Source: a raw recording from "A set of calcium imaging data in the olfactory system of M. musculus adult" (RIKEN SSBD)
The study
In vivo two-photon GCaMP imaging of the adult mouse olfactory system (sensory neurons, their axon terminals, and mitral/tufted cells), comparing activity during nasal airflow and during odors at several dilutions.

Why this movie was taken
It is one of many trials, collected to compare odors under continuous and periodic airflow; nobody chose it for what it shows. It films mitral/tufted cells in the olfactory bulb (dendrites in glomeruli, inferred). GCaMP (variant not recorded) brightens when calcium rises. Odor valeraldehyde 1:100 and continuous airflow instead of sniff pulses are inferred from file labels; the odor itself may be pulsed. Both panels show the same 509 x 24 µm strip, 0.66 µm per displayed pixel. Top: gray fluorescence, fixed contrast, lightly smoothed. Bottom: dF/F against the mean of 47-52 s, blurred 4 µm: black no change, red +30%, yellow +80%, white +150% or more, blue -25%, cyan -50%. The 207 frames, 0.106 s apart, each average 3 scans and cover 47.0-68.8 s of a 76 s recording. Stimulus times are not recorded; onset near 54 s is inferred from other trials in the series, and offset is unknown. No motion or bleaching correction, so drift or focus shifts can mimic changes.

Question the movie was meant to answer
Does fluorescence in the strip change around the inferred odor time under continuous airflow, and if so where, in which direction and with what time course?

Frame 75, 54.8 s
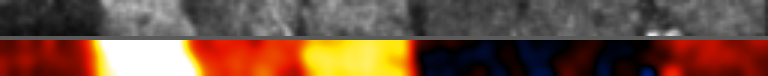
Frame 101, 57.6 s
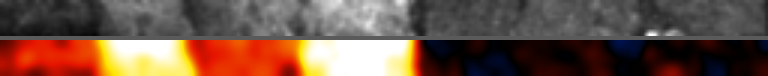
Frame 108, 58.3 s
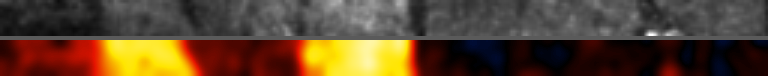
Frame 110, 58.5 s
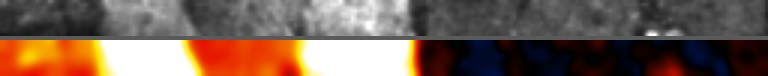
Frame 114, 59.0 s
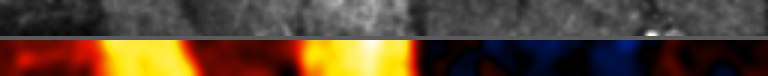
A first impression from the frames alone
The fading excitation looks like a sinking floor under a preserved pulse response. Seen: in the notes' readings, peaks fall from about 65-70% to 43-45% while troughs fall from about 27% to 8%, then to near 0% at the last, longer trough. The pulse-locked swing therefore stays at roughly 30-45 points throughout. When pulses stop, the floor keeps sinking to about -24%. Inference: this is not simple loss of drive per pulse. A slow suppressive or adapting process seems to start during the odor and subtract from the response, so the post-odor suppression may be the same process unmasked. The dimmest stretch does the opposite: its peaks grow while late troughs stay near 10-17%. Indicator summation and nonlinearity could produce part of this.

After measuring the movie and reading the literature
Odor response sinks while its pulses persist
In one patch of mouse smell-circuit tissue, repeated odor pulses kept adding nearly the same flicker of light while the level beneath it sank, and the patch stayed dimmer than before for at least 7 seconds after the pulses stopped.

Mitral and tufted cells relay smell from glomeruli to the brain. When an odor comes in pulses their response often fades. Each pulse may drive them less, or something slow may move the level beneath the pulses. The first reader proposed the second for one tuft, and took the later darkening to be the same process unmasked.

What could not be shown comes first. Odor duration never varied, so the unmasking idea lacks its decisive test. Calcium is not firing, and pure loss of gain seen through a strongly saturating indicator reproduces the continuous-airflow figures well. The main movie alone therefore does not prove subtraction.

The observation itself holds. Over ten pulses, peaks fall from about 70 to 42% and troughs from 28 to 8%, while the swing falls from 41 to 35 points. Afterwards the tuft drops to -24% and is still at -19% at the end. The 'near 0%' trough was really the final decay. Spill, motion and scan averaging do not explain this; a falling baseline before the odor adds some sag.

It repeats in 4 of 4 valeraldehyde trials of this one tuft. The two periodic-airflow trials are most telling, because there the tuft follows each sniff before any odor. The odor lifts the mean by 16-22 points and it sags to 5-9, while the sniff swing holds at 47, 47, 47 and 41, 40, 41. Just after the odor the mean is -16 and the swing is 39 and 36, so it is then modestly reduced. The rhythm also shifts later. During the odor the floor never falls below its pre-odor floor; it is an added lift that decays, and suppression appears only afterwards. The same measures find the opposite elsewhere: T1 under benzaldehyde loses peak and swing together, and T6 loses swing with an almost fixed floor.

The link to the undershoot is weak. The fitted pedestal is too large in 6 of 6 trials. Benzaldehyde fades the tuft but leaves a smaller, recovering undershoot. Over 26 glomerulus-trials, sinking and undershoot are unrelated (rho 0.08); within this tuft they may rise together, but six trials in two odor groups do not establish it. A decaying lift followed by a separate suppression is at least as good. Dim tufts may have no ongoing signal to lose, and a tuft average may mix different cells.

Adapting, tonic and suppressive responses are known at this stage; the nearest paper I opened is PMC8059884. What remains new is the separation of level from swing in one tuft. The source paper was not found. Cause and site are untested.

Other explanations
1. Gain loss with a saturating indicator. For: reproduces continuous-trial numbers; B42 raw fit is equal for gain and subtraction. Against: needs underlying gain to fall to 0.33 (V45) or 0.13 (V44) with baseline already far up the indicator curve; does not itself produce the below-baseline level after odor; sniff swing equal at means of about 0, +20 and +7 in 2 periodic trials is not what compression predicts unless a compensating change occurs. Indicator curve unknown. About 20%.
2. Gain loss with a linear indicator. Against: troughs fall far more than swing in 4 of 4 valeraldehyde trials. About 4%.
3. A decaying excitatory lift plus a separate post-odor suppression. For: a dying positive pedestal is mathematically the same as a growing negative one; sizes do not match in 6 of 6 trials; the two dissociate elsewhere: T1 and T3 under benzaldehyde fade without undershoot (4 of 4), T5 hardly fades yet ends -6 to -12% (2 of 2). Against: T1 and T3 start dim and may have no tonic signal to lose. About 40%, the leading account.
4. One slow subtractive process throughout (first reader). For: sag and undershoot are both larger for valeraldehyde in T2. Against: see pedestal mismatch. About 30%.
5. Mixed cells: a tuft average could add steady pulsed cells to slowly adapting unpulsed cells, giving a level shift without subtraction in any cell. Not testable here; compatible with 3 and 4.
6. Drift, focus, bleaching, spill. Against: one tuft, 4 of 4 valeraldehyde trials, small shifts, partial recovery. For: falling pre-odor baseline in 3 of 4 continuous trials. About 5% as main cause.
Receptor adaptation, inhibition and intrinsic currents are possible mechanisms of 3 or 4; none is tested.

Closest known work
Nearest: PMC8059884 (opened, passages). Glutamate input to mitral/tufted dendrites adapts, facilitates or is suppressed over inhalations, with tonic parts, and 3.5% of glomerulus-odor pairs are excitatory then suppressive or mixed. Same: odor- and glomerulus-dependent adaptation and suppression. Left as new: separate trough and swing measurement showing a level shift under a nearly steady sniff swing, in one tuft.
PMC3610170 (opened, passages): mitral/tufted GCaMP2 responses modelled as summed sniff responses; a single amplitude could not fit, so amplitude was made to decline with sniff number. Differs: amplitude loss rather than level shift.
PMC8474650 (opened, passages): mitral/tufted output adapts while receptor input stays relatively stable, over repeated presentations 6 s apart. No floor/swing split in passages read.
PMC4672005 (opened, passages): spiking changes with concentration and adaptation; no pedestal test in passages read.
PMC13116878 (opened, passages): basal glomerular activity depends partly on airflow-evoked receptor spiking; relevant to which tufts can undershoot.
PMC4585128 (opened by keyword, no match; abstract): habituation after a 30 s odor, titled as reduced peripheral input.
A check searched for linear summation of sniff and odor and found no such paper.

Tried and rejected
Decoding error, spill, motion, patchiness and linear drift as sole cause rejected. One pedestal predicting the undershoot: too large in 6 of 6. Fade predicting undershoot across 26 glomerulus-trials: rho 0.08. Deconvolution: two periodic fits hit the lower time-constant limit and were discarded; benzaldehyde fits hit the 6 s limit, so their pedestal values are rough.
NOT rejected: gain loss through a saturating indicator for continuous trials.
RAW-DATA HANDLING: averaging three scans lowers a 0.6 s swing by a constant 5%, so it cannot make the sag. Normalising to 47-52 s and keeping the detector offset rescale percentages but not ratios of swing. Spatial averaging merges many dendrites and could blend different cells. The excerpt ends at 68.8 s, so full recovery is unseen. Not testable: odor duration, stimulus trace, indicator variant, number of mice (probably one field in one mouse).

